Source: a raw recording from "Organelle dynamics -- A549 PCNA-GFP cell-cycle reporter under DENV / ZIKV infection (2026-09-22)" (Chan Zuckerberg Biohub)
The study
Live A549 human lung adenocarcinoma cells, endogenously tagged with PCNA-GFP, were seeded at 70,000 per well and left uninfected or infected with Dengue or Zika virus at MOI 5. They were imaged in 3D on the mantis label-free and light-sheet microscope. The collection has 28 fields per condition, one well each; fields of one well can overlap, so they are not independent replicates.

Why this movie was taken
It is one of the uninfected fields, for comparison with the infected wells; nobody chose it for what it shows. Left panel: PCNA-GFP (white), a reporter of DNA replication foci and S phase, as a projection that may not span the cells' whole depth, reduced in size, at gamma 0.55 and fixed contrast; the brightest parts can saturate. Right panel: label-free phase of the same field, one plane. There are 91 frames, 30 min apart, from 3 h to 48 h after the other wells were infected; 0.227 µm per pixel. Bleaching, drift and focus are not corrected. No channel reports infection, and the archive's virtual stains are not shown.

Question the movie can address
How do the level and pattern of PCNA-GFP in nuclei, and the cells' shape, position and number, behave over time without virus?

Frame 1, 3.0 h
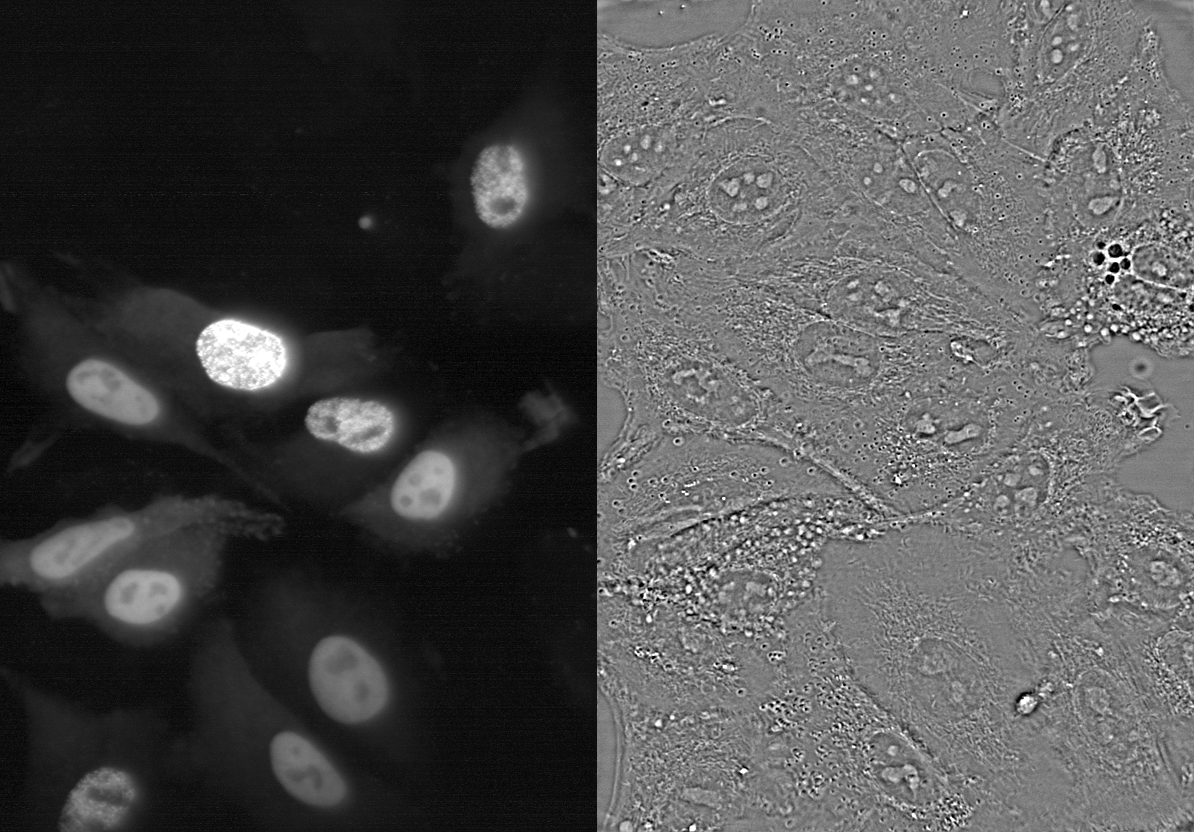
These A549 cells form a nearly confluent sheet of flattened, spread epithelial cells, in which PCNA-GFP follows each nucleus through the cell cycle. PCNA is the sliding clamp that holds DNA polymerases on their template. In G1 and G2 it is mostly diffuse in the nucleoplasm; in S phase it is loaded at replication forks, which cluster into foci whose pattern shifts from many fine foci early to fewer, coarser ones late. The movie tests how this cycle, and cell shape, position and number, run without virus.

The population is unsynchronised. Four nuclei carry dense PCNA foci across the nucleoplasm, so these cells are replicating DNA, probably in early to mid S; the brightest is partly saturated, which makes its stage harder to judge. Six others hold smooth PCNA that spares the nucleoli, fitting G1 or G2, which one frame cannot separate. Phase shows many further nuclei with clear nucleoli but no detectable PCNA-GFP, especially in the upper sheet. Those cells may have lost or never carried the tag, have left the cycle with little PCNA, or lie outside the projected depth. No cell is clearly in mitosis, and open space remains at some sheet edges, notably beside a granular, vacuolated cell.

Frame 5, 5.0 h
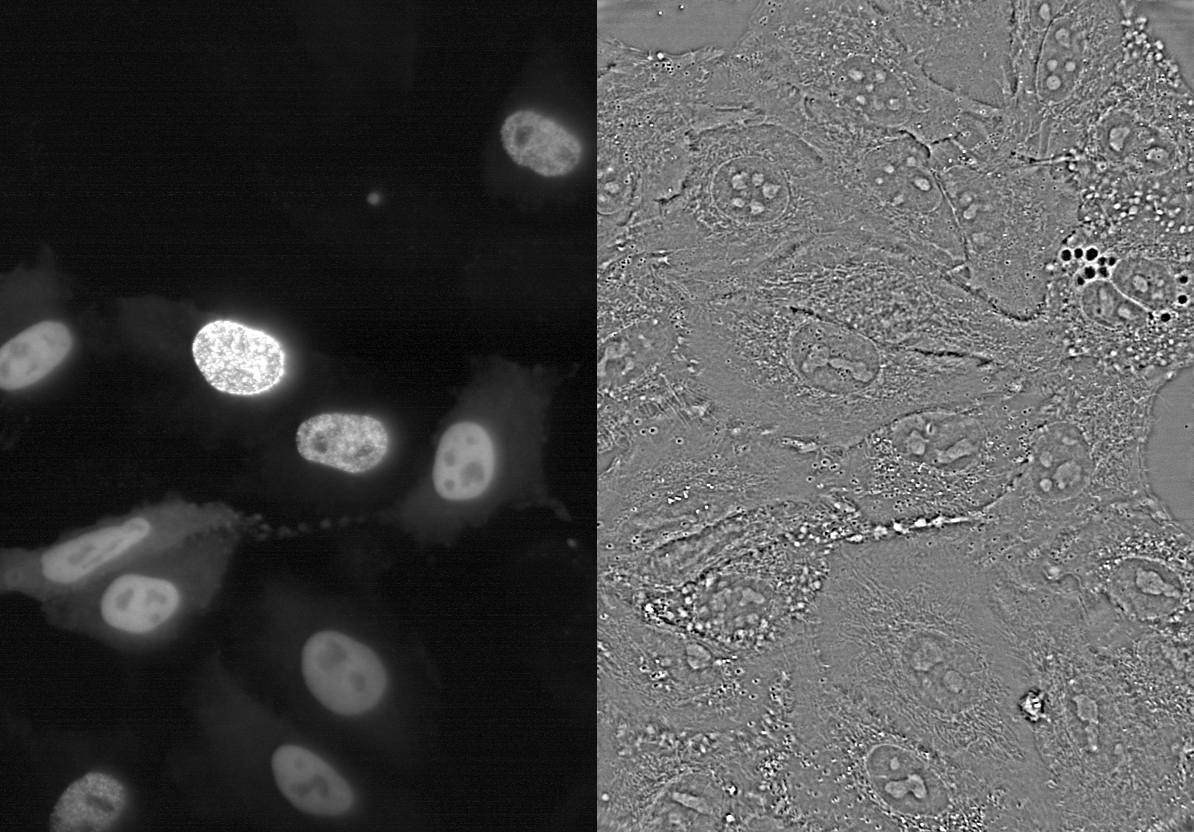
The sheet is rearranging while its DNA synthesis continues: two hours is a small part of S phase, which typically lasts several hours. All four nuclei with PCNA foci keep them. In the brightest, the foci resolve into finer points, some along the nuclear rim; in its neighbour, they stay dense while the nucleolar voids become less distinct. Forks may be moving to new domains, such as peripheral heterochromatin, but saturation and shifts in nuclear depth could mimic this. The six nuclei with diffuse PCNA gain no foci, so none visibly enters S. No tagged cell divides.

Cells move at different rates. One diffuse-PCNA cell travels about 20 µm, most of a nuclear length, turning as it reaches the left edge of the field, while the brightest replicating nucleus barely shifts. Another diffuse-PCNA cell migrates about 10 µm the opposite way and spreads a fresh margin, so the sheet covers part of the gap by the vacuolated cell. A beaded PCNA-GFP strand now runs from the elongated cell pair towards this second migrating cell, probably thin retraction fibres carrying cytoplasm, though its parent cell is uncertain.

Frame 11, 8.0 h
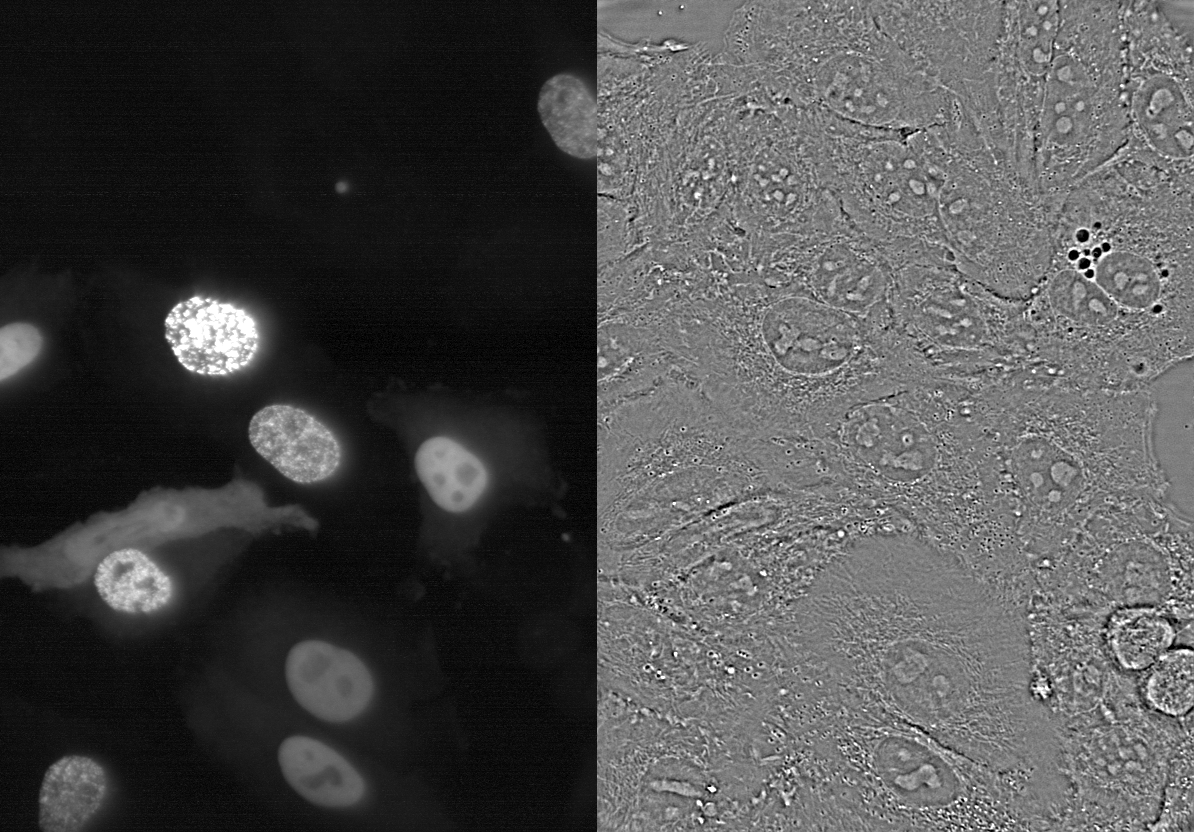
An untagged-looking part of the sheet proves to be proliferating. Four cells without detectable PCNA-GFP divide. The first, just above the brightest replicating cell, is drawn into a spindle shape at 5.5 h with a band of chromosomes across its middle, and holds two nuclei by 6.0–6.5 h. Another in the upper sheet retracts onto fibres at 6.5 h, splits by 7.0 h and has respread by 7.5 h. Beside the gap-side cells of the lower sheet, one pair forms by 7.0 h and another by 8.0 h, still rounded. These cells, at least, have not left the cycle, so a missing tag or limited projection depth better explains their dark nuclei.

The rounder nucleus of the elongated pair switches from diffuse PCNA at 5.0 h to foci at 5.5 h, so it was in G1 and entered S within 30 min. In the brightest nucleus, foci become coarser and more separate, fitting progress towards later S.

The adjacent elongated nucleus loses its PCNA excess over the cytoplasm, mostly by 6.5 h, while its cytoplasm brightens and its front advances. PCNA probably leaked out through a ruptured envelope or was no longer retained; a depth shift could contribute.

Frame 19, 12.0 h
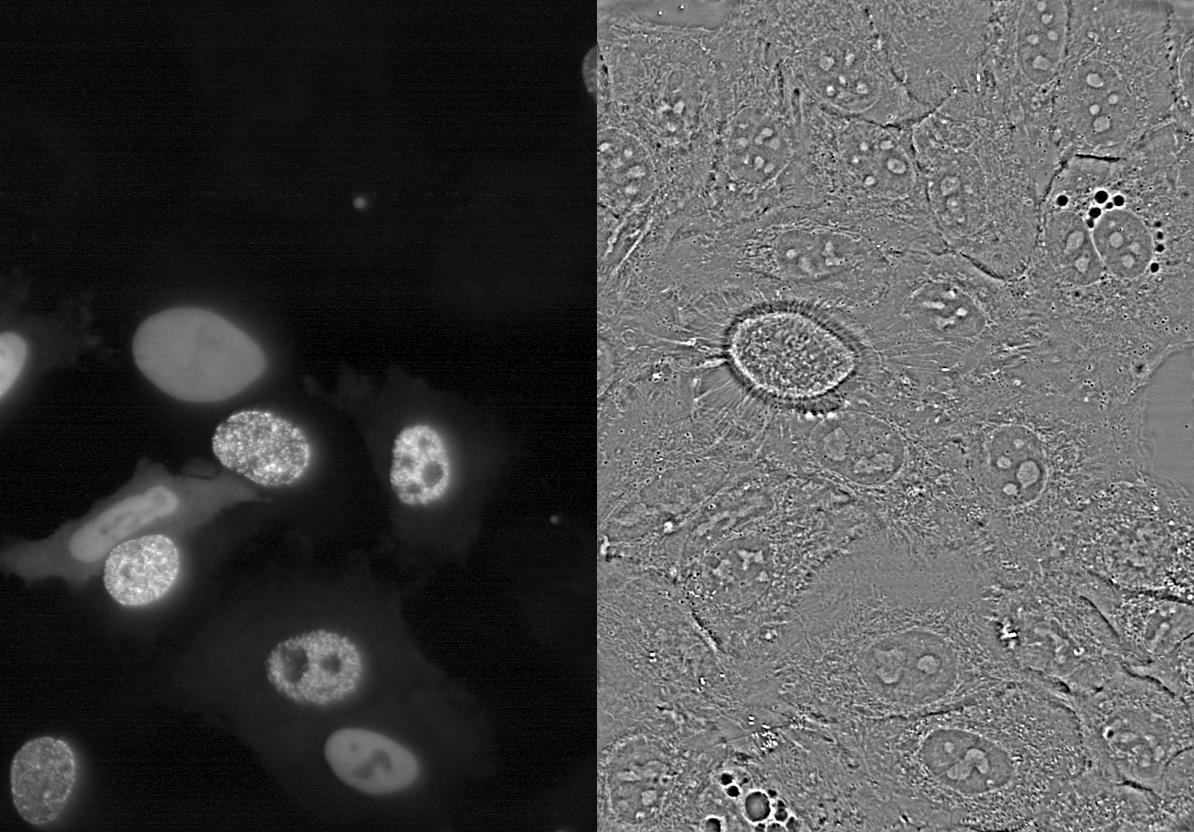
The cycle now runs through its S, G2 and M steps in one cell. The brightest nucleus gathers its PCNA into fewer, large foci by 9.5 h, the late-S pattern typical of late-replicating heterochromatin. By 10.0 h the clamp is almost entirely diffuse around dark nucleoli, with a few residual points, so replication is finishing; the nucleus stays smooth at 11.5 h. By 12.0 h the cell has rounded on retraction fibres and PCNA fills it at lower intensity: the envelope has broken down and the nuclear pool has diluted into the cytoplasm. G2 therefore lasted roughly 1.5–2 h.

Two diffuse-PCNA cells prove to have been in G1. The large lower one gains sparse foci by 9.5 h, then many more; the migrating one switches between 10.0 and 10.5 h. Its lower neighbour stays diffuse.

The elongated nucleus slowly regains PCNA above its cytoplasm, favouring a transient rupture, resealing and reimport, though a depth change remains possible. The late-dividing untagged daughters have respread.

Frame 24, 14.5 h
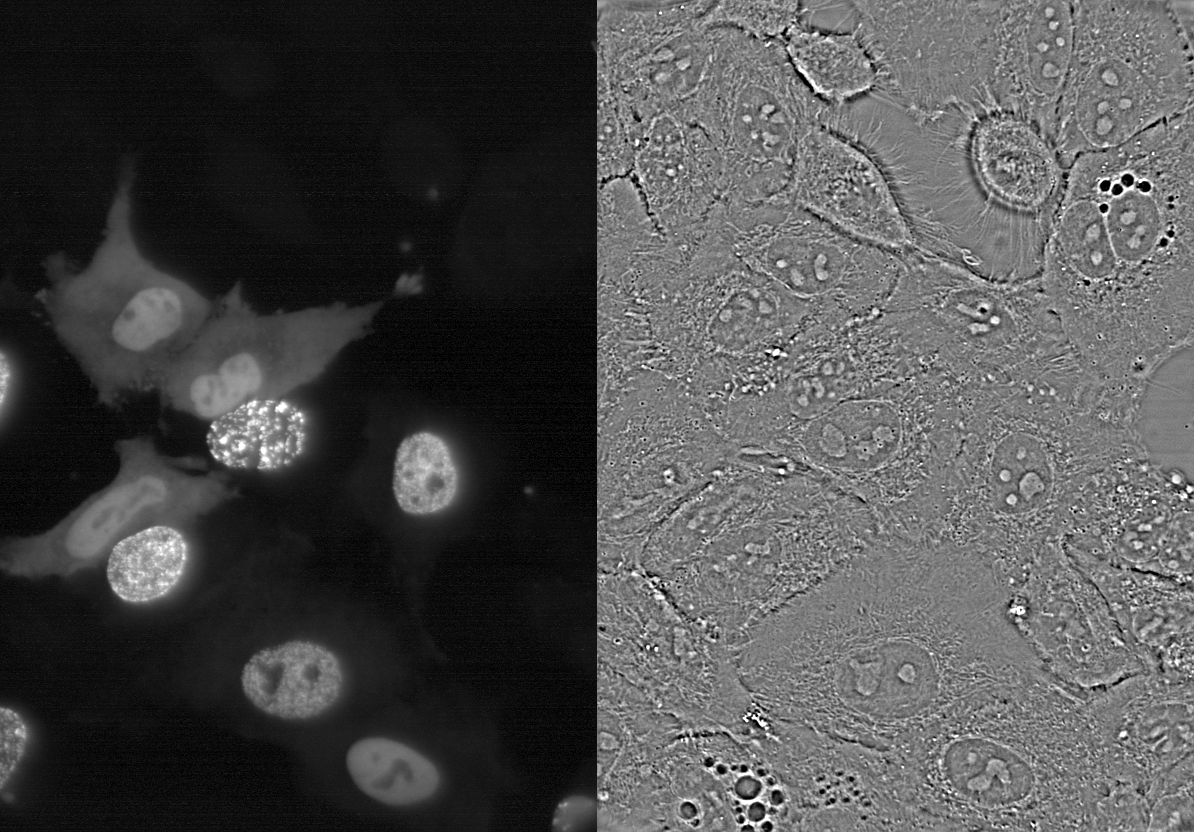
The tagged mitotic cell divides and its daughters rebuild their nuclei. By 12.5 h it has split into two blebbing cells, each with PCNA reduced over a small area, probably compact chromatin. By 13.0 h they are respreading, and their nuclei barely exceed the cytoplasm in PCNA. That excess grows through 14.5 h as nucleoli reappear, fitting gradual reimport in early G1; neither has foci. One daughter's nucleus becomes deeply indented.

The replicating nucleus beside them coarsens its foci from 12.5 h, progressing into late S. The nucleus at the left edge switches from diffuse PCNA to foci between 12.5 and 13.0 h, entering S.

The elongated nucleus loses much of its regained excess after 13.0 h, so recovery was not sustained; its envelope may have leaked again, though depth may contribute.

Untagged cells divide in a burst. One near the gap rounds at 12.5 h and is a pair by 13.0 h. In the upper sheet one rounds at 13.5 h and is a pair by 14.0 h, and another rounds at 14.0 h and is splitting by 14.5 h. Two more, one drawn out and one round, have retracted onto fibres by 14.5 h, probably for mitosis, and their withdrawal opens a gap between them.

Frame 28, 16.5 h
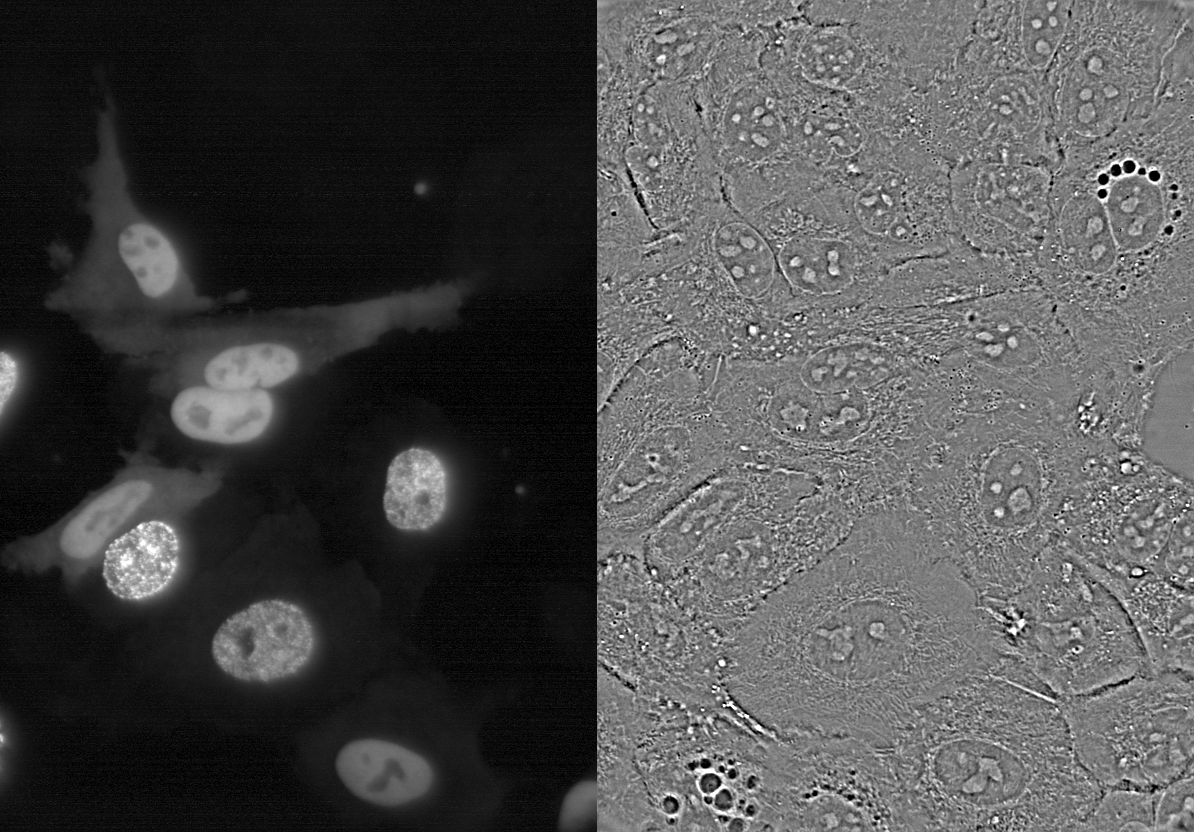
A second tagged cell completes DNA synthesis. The nucleus beside the new daughters resolves its PCNA into fewer, well-separated foci by 15.0 h; by 15.5 h the clamp is diffuse around clear nucleoli with a few points left at the rim, and by 16.0 h it is smooth. The last heterochromatic forks therefore finish and PCNA unloads within about 30 min, so the cell should now be in G2. A nucleus cut by the lower edge also loses foci by 15.0 h, probably for the same reason.

The daughters keep concentrating PCNA in their nuclei while their cytoplasm dims, and the indented nucleus rounds out, fitting continued reimport in G1; neither has foci. Beside the elongated nucleus, the cell that entered S at 5.5 h now forms brighter interior clusters, so its S phase has lasted 11 h. The lowest nucleus, diffuse throughout, is more likely in long G1 or arrested than in G2.

Both retracted untagged cells beside the gap have divided by 15.0 h; the daughter cells and their neighbours respread, closing the gap by 16.0 h.

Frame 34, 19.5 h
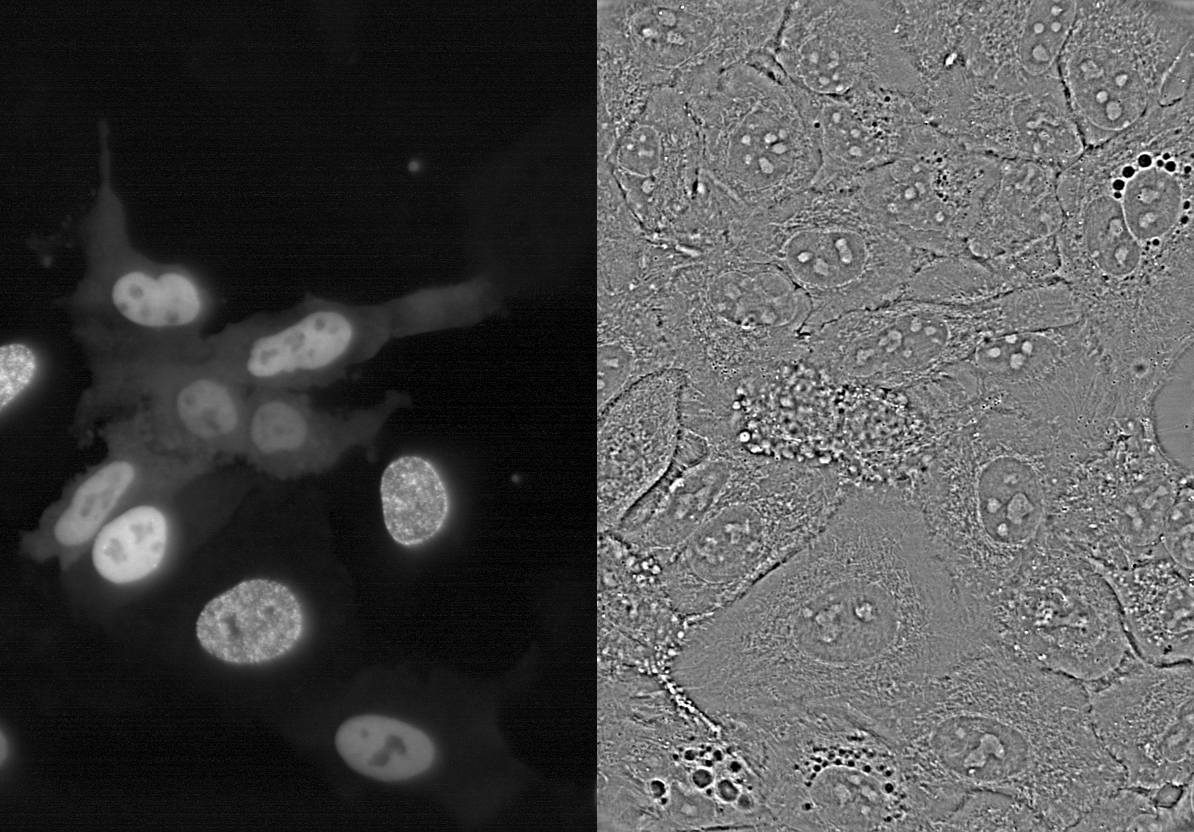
A second tagged cell goes from G2 through mitosis, and another ends S phase. In the cell that finished replicating by 16.0 h, the nucleolar voids vanish at 18.0 h while PCNA stays nuclear: nucleoli are disassembling in prophase before the envelope opens. By 18.5 h the cell is round and PCNA fills it, with a faint band probably marking the metaphase plate. By 19.0 h it is two blebbing daughters with PCNA already slightly concentrated centrally; by 19.5 h they respread with distinct nuclei, as import resumes. Its G2 lasted about 2–2.5 h, close to the first cell's.

Beside the elongated nucleus, the cell that entered S at 5.5 h gathers PCNA into large foci by 18.0 h, has fewer by 19.0 h and none by 19.5 h, so its S phase lasted about 13.5 h. The released clamp stays bright in the nucleoplasm. The elongated nucleus itself again gains PCNA over its cytoplasm, so its retention fluctuates.

The large and migrating cells remain in S with many fine foci; the older daughters, without foci, remain in G1.

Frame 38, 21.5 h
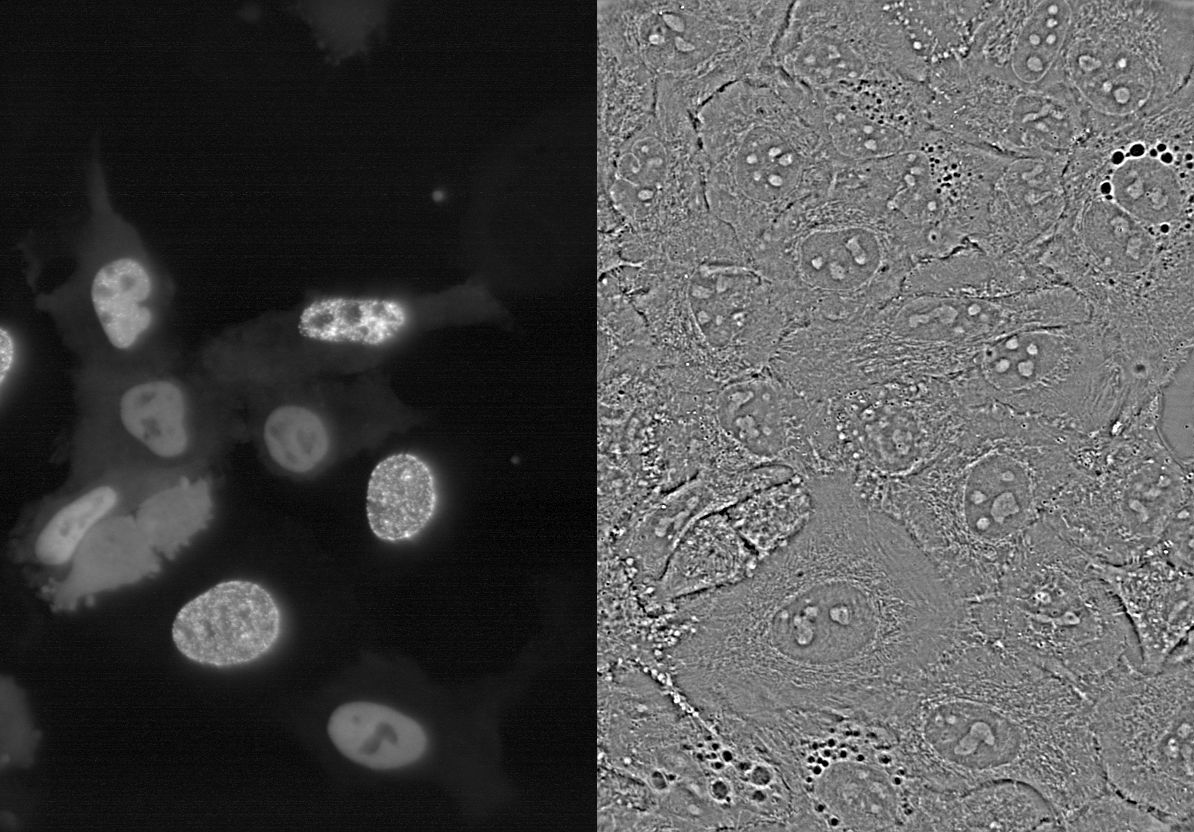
The first daughters complete G1 and start copying DNA, so one lineage has now passed from S through mitosis back into S. Born at 12.5 h, one gains intense PCNA foci between 20.0 and 20.5 h and its indented sister between 21.0 and 21.5 h. G1 therefore lasted about 8 and 9 h: sisters are only loosely synchronised.

The cell that finished S by 19.5 h still holds PCNA in its nucleus at 20.0 h, fills with it by 20.5 h after envelope breakdown, and is two blebbing daughters by 21.0 h. Its G2 took only about 1–1.5 h after a long S. At 21.5 h the daughters respread with little nuclear PCNA, so reimport has barely begun. The daughters born at 19.0 h are further along, with clearer nucleoli and dimmer cytoplasm.

At the left edge an untagged cell rounds by 20.0 h and forms a pair by 20.5 h; a tagged cell below it also rounds and then blebs, probably dividing. The large and migrating cells remain in S, while the lowest nucleus stays diffuse.

